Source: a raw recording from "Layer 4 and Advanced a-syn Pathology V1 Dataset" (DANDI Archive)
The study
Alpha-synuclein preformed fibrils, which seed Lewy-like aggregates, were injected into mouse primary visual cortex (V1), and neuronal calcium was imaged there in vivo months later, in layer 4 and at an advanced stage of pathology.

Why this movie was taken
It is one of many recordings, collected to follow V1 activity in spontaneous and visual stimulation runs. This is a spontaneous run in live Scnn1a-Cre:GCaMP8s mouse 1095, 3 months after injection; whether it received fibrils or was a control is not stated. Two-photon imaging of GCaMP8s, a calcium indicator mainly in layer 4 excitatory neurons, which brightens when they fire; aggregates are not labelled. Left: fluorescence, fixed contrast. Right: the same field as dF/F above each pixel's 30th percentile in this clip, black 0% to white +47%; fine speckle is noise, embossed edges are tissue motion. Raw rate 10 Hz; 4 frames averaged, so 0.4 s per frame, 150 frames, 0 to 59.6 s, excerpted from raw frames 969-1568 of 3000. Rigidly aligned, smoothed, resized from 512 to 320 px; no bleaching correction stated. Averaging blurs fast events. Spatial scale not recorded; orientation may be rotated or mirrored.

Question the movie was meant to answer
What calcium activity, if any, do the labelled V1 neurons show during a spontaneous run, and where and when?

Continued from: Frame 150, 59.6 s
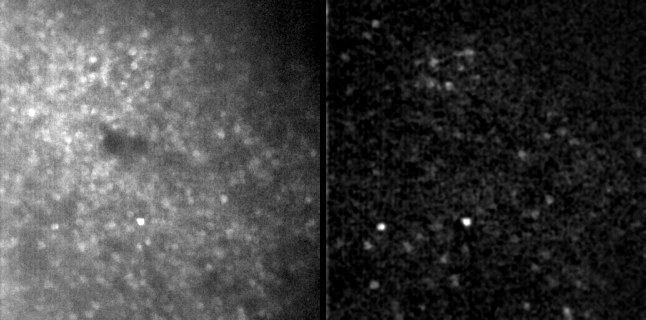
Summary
Layer 4 excitatory neurons receive thalamic and local cortical input; when they spike, calcium enters and brightens GCaMP8s, then the signal fades as calcium is cleared. Over this minute, firing stayed sparse and moved among small, changing sets of cells. Three somata beside the gap led at 0.0 s. The busiest moment came at 11.2–12.0 s, when many scattered neurons rose within about a second, and two well-separated neurons dominated at 22.4–23.2 s. Quiet spells around 18 s, 30–34 s and 36.8 s separated these rounds. Local groups sometimes fired nearly together, as in a pair at 42.4 s and a trio at 46.4 s, but their members then decayed at different rates. A few neurons stayed bright for many seconds, probably through repeated spiking. Field-wide lifts recurred through the minute, including at 1.6, 11.6, 12.8–13.2, 15.2, 22.4, 35.2, 39.2, 46.0, 52.0 and 54.8 s. Some came with a sideways tissue shift, others did not. By 59.6 s two neurons below the gap dominated.

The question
Largely answered for single cells. The labelled neurons show clear spontaneous activity: compact, fixed-position somata that rise and fall independently of the background. Good examples are 0.0 s, 23.2 s, 40.8 s, 46.8 s and 59.6 s. Active cells lay around the gap, on both its sides and out to the field borders, without a visible travelling wave or sustained population burst. Firing was not fully independent, however. About 32 of 135 detected spots were raised together at 11.6 s, where up to 22 would be expected if each cell's timing were shuffled, and sharp onsets clustered beyond chance at 11.2–11.6 s and 46.4 s. The 11.2 s cluster came without measurable tissue shift, so shared drive is likely; at 11.6 s and 46.4 s movement may add. What the diffuse lifts mean is unresolved, because the unlabelled gap gains up to about 5% in some of them. Spike counts, firing order within 0.4 s, and activity in the dim corner cannot be judged. The movie says nothing about pathology, since treatment is unstated.

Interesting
1. Some neurons recur together. Two of the 0.0 s trio are bright again from 40.0 s without the third, and again at 46.4 s with a new partner. Their signals track each other over the minute (correlation 0.87) better than at any of 140 time offsets (at most 0.63). This could mean a recurring partial ensemble or common input. Confidence is fairly good for recurrence, low for an ensemble, because it rests on about three episodes. Test with cell-segmented traces over all 3000 frames against time-shuffled controls.

2. Some bouts last about 8–11 s, as in one trio member (46.4–54 s) and the far-border neuron (45.2–56 s). Sustained spiking is likelier than slow calcium clearance, since other cells here dim within a second or two. In other work, fibril-injected mice showed raised spontaneous activity and synchrony in layer 2/3 of somatosensory cortex (PMC8643497), but a link here is only a guess. Test with targeted electrical recording, then compare bout lengths between fibril and control animals, with aggregates stained afterwards.

3. Field-wide lifts recur irregularly, and only some coincide with sideways motion. At 12.8 and 15.2 s the tissue shifted and the gap brightened too, pointing to an optical part; at 35.2 s there was little shift and the gap barely rose, leaving more room for neuropil input, a depth change or blood volume. I am unsure which dominates. Test with a calcium-insensitive reference fluorophore, pupil and running records, and depth-motion tracking.

